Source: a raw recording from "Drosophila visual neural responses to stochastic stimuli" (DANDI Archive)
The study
The authors altered ion channel or receptor expression in single cell types of the Drosophila motion-detection circuit, to ask how the timing of excitatory and inhibitory inputs bears on the speed tuning of the direction-selective T4 and T5 cells. Mi1 is an excitatory medulla input to T4.

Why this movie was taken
It is one of many recordings of Mi1 responses in flies with different manipulations. This living female carries RNAi against a nicotinic acetylcholine receptor in Mi1. One panel shows two-photon fluorescence (930 nm) of GCaMP6f in Mi1 neurons in the optic lobe, brighter when calcium rises. Visual stimuli were used in the session, but what was shown during this clip, and when, is not stored. It is an excerpt (raw frames 7603-8382 of 11577), 4 raw frames averaged per frame, about 0.31 s apart, 0-59.69 s assuming 13 Hz (a series header says 3 Hz, taken as an error). Contrast is fixed, with 1 px smoothing. Frames appear already motion-corrected, so black margins or jumps may be artefacts; stripes or uniform flicker are probably stray stimulus light. Scale is unknown; the view may be rotated or mirrored.

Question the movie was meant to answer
Does Mi1 calcium signal change over time in this fly during a visual-stimulus session, and if so, where and how?

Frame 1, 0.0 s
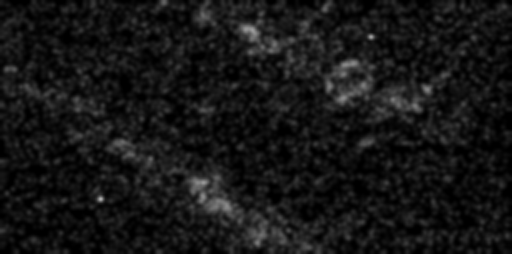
Mi1 neurons repeat once per column across the medulla, each with a soma in the overlying cortex and a neurite that arborizes mainly in layers M1, M5 and M9–10. Work in other flies shows that they depolarize to brightening: light lowers L1's glutamate release and so relieves Mi1 of inhibition. GluClα chloride channels carry part of this, but losing them from Mi1 alone is not enough to abolish the response, and GABA receptors contribute too [PMC6845231]. Mi1 then excites T4 dendrites in M10 with acetylcholine. Mi1 also receives cholinergic input from L3 and L5 [PMC7655108], so knocking down a nicotinic receptor subunit could weaken or reshape its responses. The recording probes whether calcium still changes over time in these cells.

In this frame, GCaMP6f is dim and patchy along two roughly parallel bands separated by dark tissue. The bands probably represent separate Mi1 arbor layers, or one layer and the somata, and the clumps in the better-defined band may be single columns' arbors. In the other band one ring with a dark centre, with a fainter one beside it, fits a cell body whose nucleus excludes the indicator, though a ring-like arbor is possible. Mi1 calcium appears low, but one noisy frame cannot separate rest from weak activity, and patch differences may reflect expression or focal depth.

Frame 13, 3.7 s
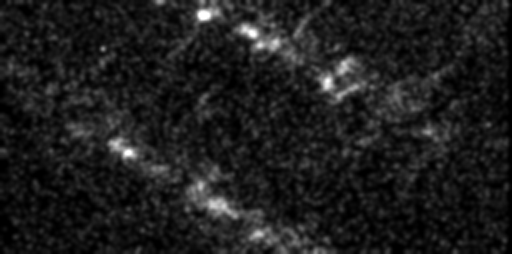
Mi1 columns probably raised their calcium in several brief steps, unevenly and in both bands, reaching their highest overall level so far at 3.7 s. GCaMP6f was faint until about 1.2 s, rose by 1.8–2.2 s, dipped by 2.8 s, rose again at 3.1 s mainly in the ringed band, dipped at 3.4 s, and climbed at 3.7 s, when the other band's column-like clumps joined. The far part of the ringed band and the outer end of the other stayed dim. The dark tissue between the bands held steady until about 1.2 s and then began to lighten and darken irregularly, probably stray light from a flickering stimulus. The rise therefore probably began with visual drive to these receptor-knockdown cells. Stray light adds a little at 3.7 s, when that tissue is lighter, but the discrete clumps gain far more.

Depolarization spreading through each Mi1 neuron could open voltage-gated calcium channels in its separate arbors, explaining shared timing, although whether the clumps belong to the same cells is not resolved. The ring has broken into a spot, a bar and a patch, so it may be looping neurites rather than a soma. Its changing shape, and thin processes coming into view, mean that a focus shift may contribute.

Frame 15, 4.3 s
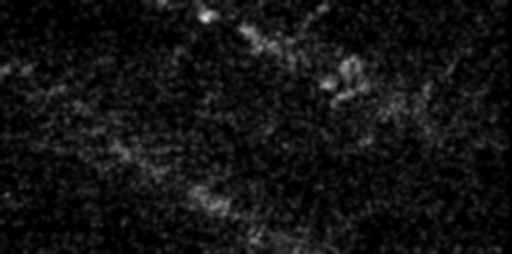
Mi1 calcium probably fell back after the 3.7 s peak, in both bands at nearly the same time. At 4.0 s most clumps were still lit, though some peaks had softened; by 4.3 s GCaMP6f had dropped across both, most strongly in the band without the ring, where the brightest column-like clumps are now faint. A fall within about 0.6 s is plausible for GCaMP6f as calcium channels close and pumps clear the ion. The background darkened sharply at 4.0 s, one frame before the main fall. In other flies Mi1 responds to light onset with a transient rise and returns to baseline when light goes off [PMC13211874], so a light response ending as the stimulus dimmed fits best, though spontaneous activity is not excluded.

Movement of the brain remains an alternative for part of the change. The ringed structure changes from spot and bar, to a cluster around a dark gap, to a small loop beside a spot and bar, faster than neurites could remodel, while thin processes come and go and faint patches emerge at the other band's outer end. The loss of stray light also exaggerates the fall slightly, but the clumps dropped much more than the tissue around them.

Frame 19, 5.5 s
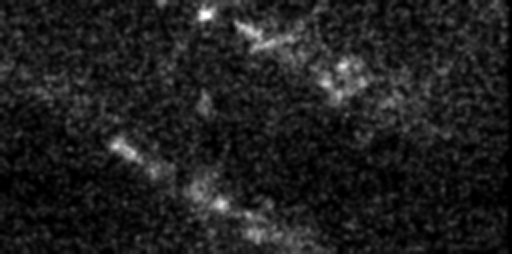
Mi1 calcium probably climbed again after the 4.3 s dip, but this time the two bands did not rise together. In the ringed band, GCaMP6f recovered by 4.6 s in the compact spot and the neighbouring elongated clump, then held roughly steady. The other band stayed fairly dim until 5.2 s, when one column-like clump brightened; by 5.5 s that clump and others along the band were clearly brighter. Depolarization should cross a neuron this small within milliseconds, so a lag of about half a second is hard to explain as spread between arbors of the same cells. It weakens my earlier shared-timing argument and suggests different columns, local calcium differences or changing focus.

Movement still contributes: thin neurites leaving the ringed band show at 4.6 and 5.2 s but fade in between and by 5.5 s, while the ringed cluster regroups into several spots around a dark gap. The background kept fluctuating and was lightest at 5.5 s, so a flickering stimulus was probably still on and could have driven different columns at different moments.

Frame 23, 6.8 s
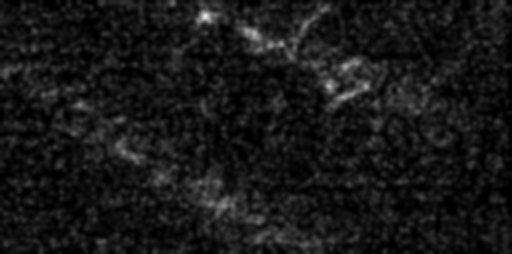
Mi1 calcium probably peaked in both bands at 5.8 s, then fell quickly. GCaMP6f jumped within one frame, most strongly in the ringed band's clumps, and had dropped sharply there and in the other band by 6.2 s. By 6.8 s the other band's columns were faint. A fast rise and slower fall fits a brief depolarization opening calcium channels, followed by calcium clearance and indicator decay. The tissue between the bands did not brighten at the peak, so stray light is unlikely to explain it.

The shared peak partly restores the case for coordinated activity that I weakened at 5.5 s. Focus is now also a less complete explanation: at 6.8 s the spot, bar and branching neurite are again resolved much as at 5.8 s, yet the clumps are far dimmer. The ring's blurring in between shows that movement persists. The background had been lightest one frame earlier, at 5.5 s, and was dark at 6.2–6.5 s, so this peak fits a response to brightening that ended as the stimulus dimmed, though one event cannot establish it.

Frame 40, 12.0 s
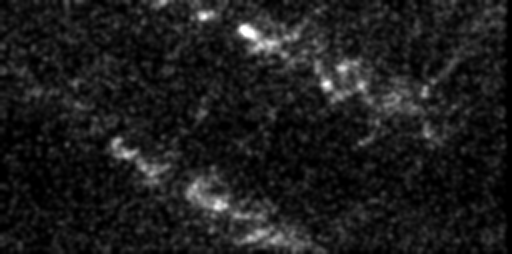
Mi1 calcium probably rose once more at about 7.1–7.4 s, then stayed low in most arbors for some four seconds before a steep, widespread rise at 12.0 s. From 7.7 to 11.7 s GCaMP6f was weak in the elongated clump and in the other band's columns toward its outer end. The other band's central columns were the exception: they stayed moderately bright and peaked at 10.2 s, with a smaller gain in the ring, so some Mi1 activity persisted there. At 12.0 s the clump, the ring and columns all along the other band brightened within one frame, strongly but less than at 5.8 s.

The background, which had flickered until about 7 s, was almost steady during the lull and began to fluctuate again around 11.7–12.3 s. The stimulus therefore probably paused, and Mi1 answered its return. Background tissue was no lighter at 12.0 s than just before, which argues against stray light. Focus still matters: the ringed band's compact spot vanished at 10.2 s while neighbours brightened, and structures are crisper at 12.0 s. The knockdown has evidently not silenced these cells, if the rises are calcium.

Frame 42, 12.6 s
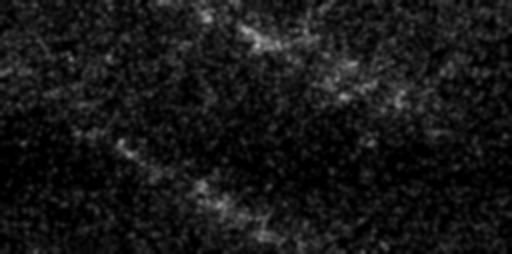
Mi1 calcium probably fell across both bands after the 12.0 s peak, as in the earlier declines, so this widespread rise was also brief. By 12.3 s GCaMP6f had dropped in most clumps, but the elongated clump beside the ring and one central column of the other band stayed relatively bright, fading clearly only by 12.6 s. This uneven decay could reflect columns whose drive ended at different times, or simply higher starting calcium, as channels close and pumps clear the ion. The background darkened at 12.3 s, so the fall may mark a dimming stimulus.

Focus probably exaggerated the first step: at 12.3 s the ring's compact spots blurred into a diffuse patch and the thin outer neurites vanished, faster than arbors could remodel. By 12.6 s, however, the elongated clump and its side branch are resolved again, much as at 12.0 s yet far dimmer, so a calcium fall remains likely there. The ring itself is still too altered to judge.

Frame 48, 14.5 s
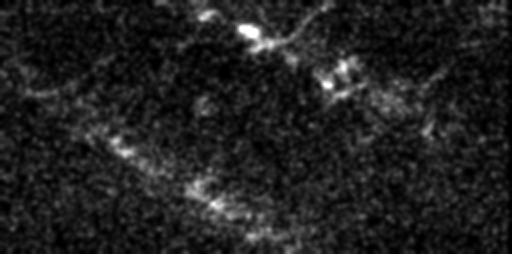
Mi1 calcium probably stayed low for over a second, then rose steeply in both bands at 14.5 s. GCaMP6f remained weak from 12.9 s, apart from a small recovery around 13.2–13.5 s, and was faint again at 13.8 s. The elongated clump beside the ring began brightening at 14.2 s while the other band was still dim. One frame later, that clump and the ring's spot were intense, and the other band's columns had brightened less. The steep onset fits depolarization opening calcium channels; differences in drive, expression or depth could explain the unequal gain.

Focus alone does not explain the rise: the ring was clearly resolved at 13.5 s, and its bar at 14.2 s, yet both were much dimmer. Movement still adds to it, as newly visible thin neurites show. The background was mostly dark from 12.3 to 13.8 s and clearly lighter at 14.2 and 14.5 s. Stray light contributes a little, but the clumps gained several times more than the tissue around them. Low calcium in the dark and a rise with the light is what an ON cell such as Mi1 should show.

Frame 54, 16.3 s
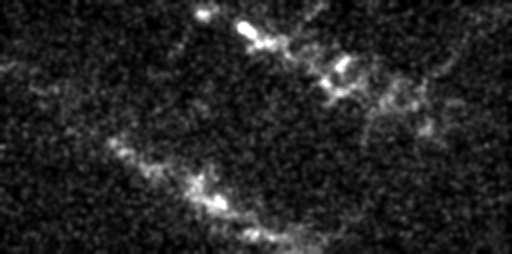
Mi1 calcium probably only partly fell after the 14.5 s peak, then rose again in both bands. GCaMP6f declined in the ring and in the other band's central columns to a low around 15.1–15.4 s, but the elongated clump beside the ring stayed bright throughout, unlike after 12.0 s. Its neurite may have received longer drive, or a new depolarization may have arrived before its calcium was cleared. One central column began recovering at 15.7 s; by 16.0 s the ring and the other band's central columns had brightened sharply, and most held to 16.3 s. Columns toward that band's outer end were already raised and gained little, so recruitment again looks uneven, though expression or depth could contribute.

The ring's bars were resolved at 15.1 and 15.7 s yet dimmer than at 16.0 s, so focus is an incomplete explanation. The background stayed lighter than average throughout and was lightest at 15.7 s, just before the rise, then slightly darker at 16.0 s. Stray light therefore cannot explain the step at 16.0 s, and sustained calcium under a light background fits continued visual drive.

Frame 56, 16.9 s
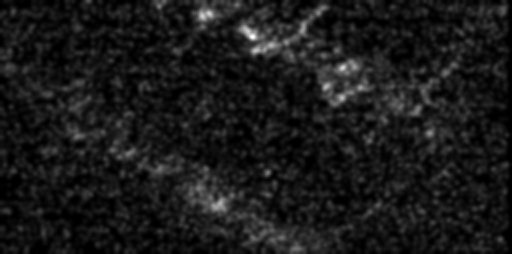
Mi1 calcium probably stayed raised for about 0.6 s after the 16.0 s rise, then fell in both bands. At 16.6 s the ring and the elongated clump beside it were still strongly lit, and a small spot in the ringed band's far part had even brightened. In the other band, columns beside the central clump had already softened, so decline may have begun there first. By 16.9 s GCaMP6f was much lower in most clumps, though the elongated clump remained among the brightest. This brief plateau suggests drive that outlasted the sharper 5.8 s event, followed by calcium clearance. The background stayed light until 16.6 s and darkened by 16.9 s, so a longer bright phase of the stimulus could explain it.

Two neurites leaving the ringed band became clearer at 16.6 s and remained traceable at 16.9 s, and the ring's bars were still resolved around their dark gap. A wholesale loss of focus is therefore unlikely there, although the ring's altered outline implies some movement. The other band's central clump looks more diffuse, so defocus may exaggerate its fall.

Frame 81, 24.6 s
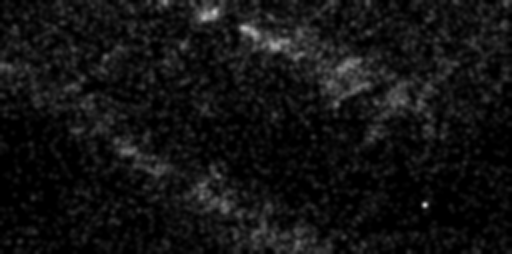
Mi1 calcium probably ran down by about 17.2 s and stayed low for over four seconds, then rose again in both bands at 21.8–22.2 s and more strongly in the ringed band at 24.0 s. The low was general, in both bands, and the ring was still recognizable around its dark gap, so lost focus alone is unlikely to explain it. During it the background was almost steady; it began to fluctuate again at about 21.5–22.5 s, as calcium returned. As after 7 s, the stimulus probably paused and resumed, about ten seconds after its previous start.

At 21.8–22.2 s the compact spot, the ring and the other band's columns toward its outer end brightened first. The elongated clump joined at 23.1 s, and at 24.0 s it and the ring peaked together while the other band gained little, which fits drive that differs between columns. By 24.6 s most arbors were dim again and the background was dark. The clump's side branch also came into better focus at 23–24 s, so movement contributes. The small lightening of the tissue at 22.2 s is too slight to explain that rise.

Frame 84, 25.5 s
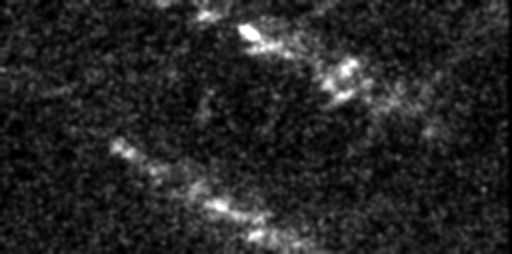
Mi1 calcium probably dropped to a brief low at 24.9 s, then rose steeply in both bands by 25.5 s. GCaMP6f recovered modestly at 25.2 s in the ring's spot and bar and in a few of the other band's columns. Within the next frame the elongated clump, the ring and a chain of columns along the other band all brightened strongly. A shared depolarization opening calcium channels would explain so abrupt a rise; the ringed band's far part gained less, so recruitment, expression or depth still differs between arbors.

Focus probably helped the first step, because the ring's spots reappeared at 25.2 s while its bar had been traceable throughout. The second step is more convincing: the ring kept nearly the same layout yet became far brighter. The background went from among its darkest at 24.6 s to among its lightest at 25.5 s. That stray light adds a little, but the clumps gained several times more than their surroundings, and calcium low after dark and high after brightening fits Mi1's ON response. The elongated clump rose with the other arbors here, which favours drive shared across columns.

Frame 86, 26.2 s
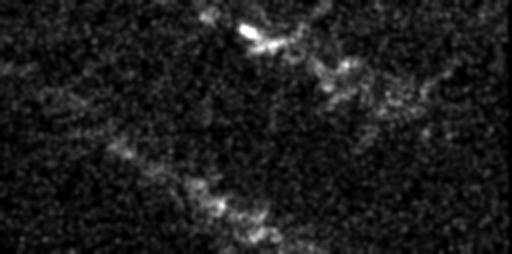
Mi1 calcium probably held near its peak for one more frame and then fell unevenly, with the elongated clump beside the ring again outlasting its neighbours. At 25.8 s GCaMP6f stayed strong in the ring, the clump and the other band's central columns, while columns toward that band's outer end had already softened. By 26.2 s the ring had dropped sharply and the other band moderately, yet the clump remained intense. As after 14.5 s, this arbor may receive longer drive or clear calcium more slowly; higher expression could also keep it bright.

The ringed band's far part, which gained little at 25.5 s, brightened at 25.8 s, but its neurites came into view in the same frame, so focus may explain that delay. Focus probably also exaggerates the ring's fall, since its crisp arc and bar became diffuse. The tissue between the bands was darker at 25.8 s while the ring stayed bright, so stray light cannot account for the peak.

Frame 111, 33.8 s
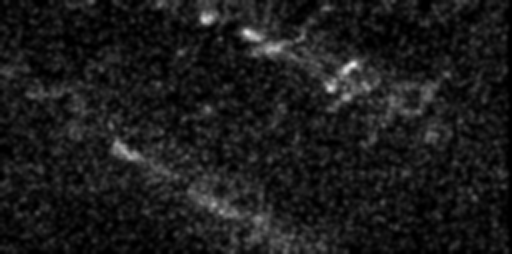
Mi1 calcium probably stayed raised until about 27.1 s, fell to a low for some four seconds, and then rose abruptly at 32.0 s. The elongated clump beside the ring was still bright at 27.1 s, and by 27.4 s had lost most of its GCaMP6f signal, so its prolonged response after 25.5 s was still finite. Both bands stayed weak from about 28 s, and the ring was sharply resolved around its dark gap at 28.6 s, so a calcium low is likely there, although blur contributes at 30.2 s. The background was almost steady throughout this low, as in the earlier ones.

The ring's spot and the other band's columns recovered slightly at 31.1–31.7 s. At 32.0 s the clump doubled its signal within one frame and the ring, its far part and the other band's central columns rose with it, one frame after the background lightened sharply. The clump dipped at 32.6 s and peaked again at 32.9 s. By 33.8 s the ring's spot and bar held while the clump had softened, so the clump does not always outlast the ring. Neurites between clump and ring also became clearer, implicating focus in part. Rises again began with the returning flicker, about ten seconds after the last.

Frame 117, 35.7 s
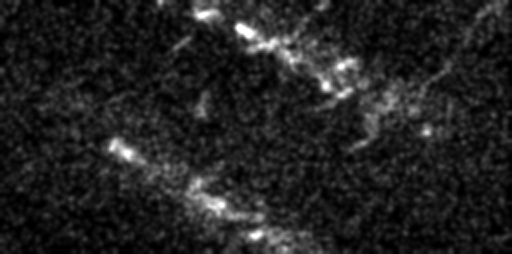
Mi1 calcium probably dipped in the other band at 34.5 s while the ringed band stayed fairly high, then climbed in both in stages over about 1.2 s, more gradually than the one-frame jumps at 5.8 and 14.5 s. The ring's spot and bar brightened first, at 34.8 s, while the other band had recovered only slightly. By 35.1 s GCaMP6f had risen in the elongated clump and along the other band's columns, and by 35.7 s several of those columns were intense. The order suggests that depolarizing drive reached different columns at different times or built up slowly, as I inferred at 5.5 s. The background darkened at 34.2–34.5 s and was light from 34.8 to 35.7 s, so a lengthening bright phase could have built this response.

Focus shapes part of this: the ring blurred at 35.4 s and resharpened at 35.7 s, when thin neurites also appeared, so the last step is probably exaggerated. The tissue between the bands was among its lightest at 35.7 s, so stray light inflates that frame a little. The other band's columns nevertheless gained much more than their surroundings, and the ring was about as bright at 34.8 s as at 35.7 s, so a calcium rise there remains likely.

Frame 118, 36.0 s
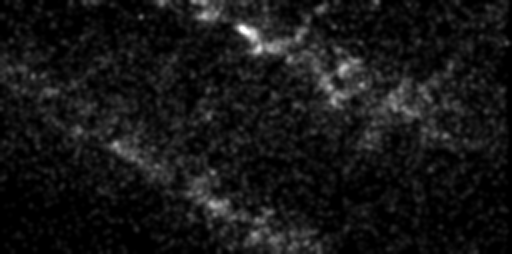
Mi1 calcium may have begun to fall after the 35.7 s peak, but a shift of the brain probably accounts for part of this one-frame drop, and the end of a bright phase for some of the rest. GCaMP6f fell most in the other band: the paired column-like clumps toward its outer end shrank to a faint, diffuse streak, while the central clump dimmed but stayed recognizable. The background darkened sharply in the same frame, so stray light fell away too, although the clumps lost much more than the tissue around them. Calcium clearance and indicator decay could lower the signal this much in 0.3 s only if drive had ended abruptly, as a sudden dimming might do.

Several structures point to a changed focal plane. The thin neurites of the ringed band's far part vanished together, the ring became a softer, more complete loop around its dark gap, and faint patches appeared farther along the other band's outer end, as at 4.3 s. The elongated clump beside the ring stayed bright and its side branch became easier to trace, so its calcium probably remained raised. Some of the other band's gain at 35.7 s may therefore have been focus, more than I allowed.

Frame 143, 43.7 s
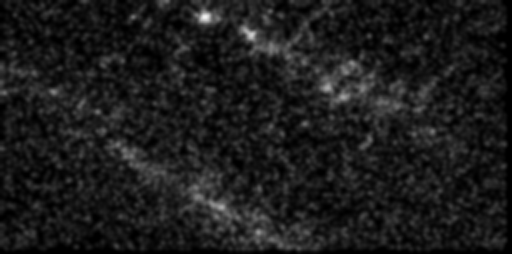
Mi1 calcium probably rebounded briefly at 36.3–36.6 s, fell through 37.2 s and stayed low for over four seconds, then rose in both bands at 43.1 s. GCaMP6f in the compact spot beyond the elongated clump, in the clump and in the other band's columns was high again at 36.3 s, so part of the drop at 36.0 s was a passing shift or dimming. The later decline lasted: from 37.5 to 41.8 s both bands were weak, apart from a small recovery of the other band's central columns at 39.4–39.7 s. The background was almost steady over that time, as in the earlier lows.

It began to fluctuate again around 42.2–42.5 s. At 42.5 s the clump, its side branch and the compact spot had brightened against dark surrounding tissue while the other band stayed faint; at 43.1 s the clump, the spot and columns all along the other band rose together, still less than at 25.5 s. The background was light in that frame, so stray light adds a little. By 43.7 s most had softened and the compact spot was brightest, which could mean local drive or focus. The return fits another restart of visual drive, about ten seconds after the last.

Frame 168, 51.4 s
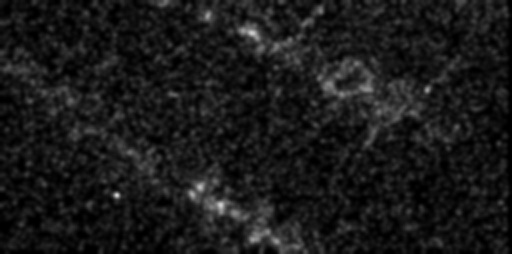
Mi1 calcium probably rose repeatedly in both bands between 44.0 and 46.5 s, strongest at 45.5 s, then fell to a low by 47.4 s that lasted, for most arbors, to 51.1 s. The ring and the other band's outer columns brightened at 44.0 s, faded at 44.3 s and recovered by 44.9 s. At 45.5 s the elongated clump and those outer columns reached this episode's peak. At 46.2 s the clump was still bright while much of the other band had softened, again suggesting drive that differs between arbors. Sharper neurites show that focus helped at 44.9 s.

From 47.4 s the background was almost steady, so the stimulus had probably paused again. The other band's central columns were less quiet than the rest, recovering at 48.3 and 49.8 s as they did at 10.2 s, and by 51.4 s they rose again with smaller gains in the clump and the ring's spot. This weak activity without flicker could be spontaneous, or partly focus. At 51.4 s the ring stayed dim although clearly outlined, so lost focus does not explain its weak signal. Its nearly continuous rim also means that I leaned too far from a soma at 3.7 s, although looping neurites remain possible.

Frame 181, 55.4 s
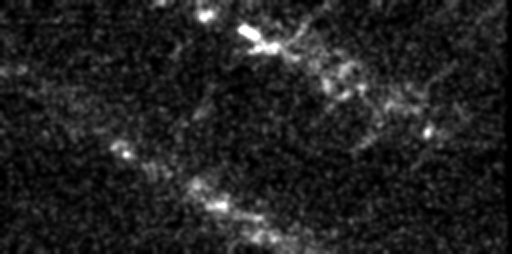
Mi1 calcium probably rose twice in both bands, with the elongated clump beside the ring staying active in between. After a low at 52.0 s, GCaMP6f rose by 52.6 s, most strongly in the clump and more modestly in the ring's spots and the other band's columns. The background lightened and began to flicker one frame earlier, at 52.3 s, so the rise again fits returning visual drive, about ten seconds after the last return. The clump and its side branch peaked at 53.2 s and stayed bright through 54.2 s while the other band's central columns softened, fitting longer drive, slower calcium clearance or higher expression in that arbor. By 54.8 s most structures were dim, and by 55.4 s the clump, its side branch and the other band's columns had rebounded sharply.

The side branch was resolved at 54.2 s yet much dimmer than at 55.4 s, and the tissue between the bands was about as light at dim 54.8 s as at 55.4 s, so neither focus nor stray light fully explains this rise. A newly visible process between the bands and a spot in the ringed band's far part show that focus contributes. The ring's continuous rim has split into separate spots, so its identity as soma or neurites remains open.

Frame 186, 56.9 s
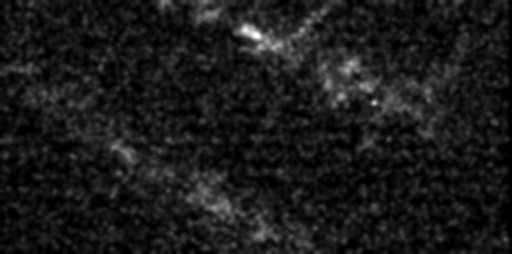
Mi1 calcium probably stayed high until 55.7 s, then declined unevenly, with a partial rebound before a drop in both bands at 56.9 s. By 56.0 s GCaMP6f had fallen sharply in the other band's central columns and in the part of the elongated clump nearest its side branch, while the clump's far end stayed intense. Some columns recovered at 56.3 s, and signal spread more diffusely along that band at 56.6 s, when the clump was also strong. By 56.9 s even the clump had softened. Its persistence again fits longer drive, slower calcium clearance or higher expression.

The ring's bar was traceable from 55.7 to 56.3 s as the signal fell, so lost focus alone does not explain the first decline. The rebound is less certain: at 56.6 s the ring blurred and the other band looked smeared, so a focus shift could have brought more arbors into view. At 56.9 s the side branch is still visible, which favours a real fall in the clump.

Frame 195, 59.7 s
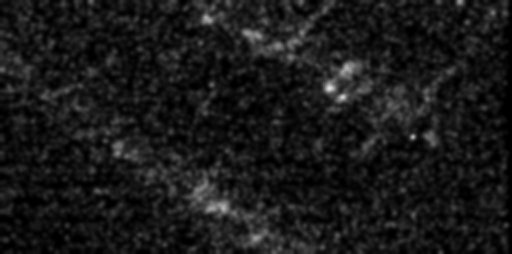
Mi1 calcium probably fell to a low in both bands by 57.2 s and stayed near it to the end, with only small, local fluctuations. GCaMP6f recovered slightly in the elongated clump at 57.8 s. At 59.1 s one compact spot of the ring brightened clearly, while the other band's columns gained little and the clump hardly at all; the spot dimmed at 59.4 s and returned at 59.7 s. These changes are no larger than those in earlier lulls, and the ring blurred at 58.8 s before resharpening, so focus may explain much of them. The clump's side branch was well resolved at 59.7 s, so lost focus alone is unlikely to explain the clump's dimness.

The background became almost steady again by about 57.2 s, so the stimulus had probably paused once more. This is the sixth active episode of roughly five seconds, and each ended as the background stopped flickering. Spontaneous activity alone would hardly keep such time, so these knockdown cells probably still respond to visual drive, with weak activity left between episodes. Without a stimulus record or unmanipulated control flies, the exact stimulus and the knockdown's effect cannot be judged.

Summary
Mi1 neurons carry brightening signals through the medulla. In other flies, light lowers L1's glutamate release and, through glutamate and GABA receptors, frees Mi1 from inhibition [PMC6845231]; Mi1 depolarizes, calcium enters, and its acetylcholine excites T4. Here GCaMP6f labels two bands of arbors, probably separate medulla layers, with column-like clumps; a ring in one band could be a soma or looping neurites.

Mi1 calcium probably rose in six episodes of about five seconds, roughly 1.8–7, 12–17, 22–27, 32–37, 42–47 and 52.5–57 s, separated by lulls of about five seconds. Within them it rose and fell over fractions of a second, with the largest shared peaks near 5.8, 16.0, 25.5–25.8, 35.1, 45.5 and 55.4 s. Signal above the surrounding tissue was nearly twice as high in episodes as in lulls in the elongated clump, the compact spot and the other band's outer columns, but only about 1.3-fold higher in that band's central columns, which stayed partly active in lulls (10.2, 49.8 s). Episodes did not weaken over the minute.

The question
Yes: Mi1 signal changes over time, in both bands, and probably follows the stimulus. Stray light in the dark tissue fluctuates during the same six episodes and is almost steady in the lulls, with about the same mean, so it cannot itself explain the higher signal. Within episodes, arbor signals (after background subtraction) follow this light by about one frame, 0.3 s (pooled correlation 0.68, positive in all six episodes), as expected of an ON cell. Receptor knockdown has therefore probably not abolished Mi1's light response.

Sideways movement was no greater in episodes than in lulls, but depth shifts, clear at 36.0 s, make single amplitudes unreliable. The stimulus itself is inferred from stray light, not recorded, and without unmanipulated flies the knockdown's effect on strength or timing cannot be judged.

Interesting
1. Mi1 alternates about every ten seconds with the flicker of stray light. This probably reflects blocks of a fluctuating stimulus separated by steady light of similar mean brightness. Confidence is fairly high for the link, lower for the design. A slowpoke-overexpressing fly from the same study also shows a recurrence near ten seconds, so it is not peculiar to this knockdown. The stimulus log would settle it.

2. Arbors often peak or fade at different times: the clump outlasts the ring at 26.2 s, but the ring spot holds while the clump softens at 33.8 s. The central columns' activity in lulls also sets them apart. Columns may view different parts of the stimulus, or depth may vary. I am moderately confident of the differences, less of the cause. Mapping receptive fields, with a calcium-insensitive red marker to correct for movement, would test it.

3. The ring changes from a nearly continuous rim to separate spots within seconds, too fast for remodelling. It is probably one structure cut at different depths, soma or looping neurites. A z-stack with membrane and nuclear markers would decide.

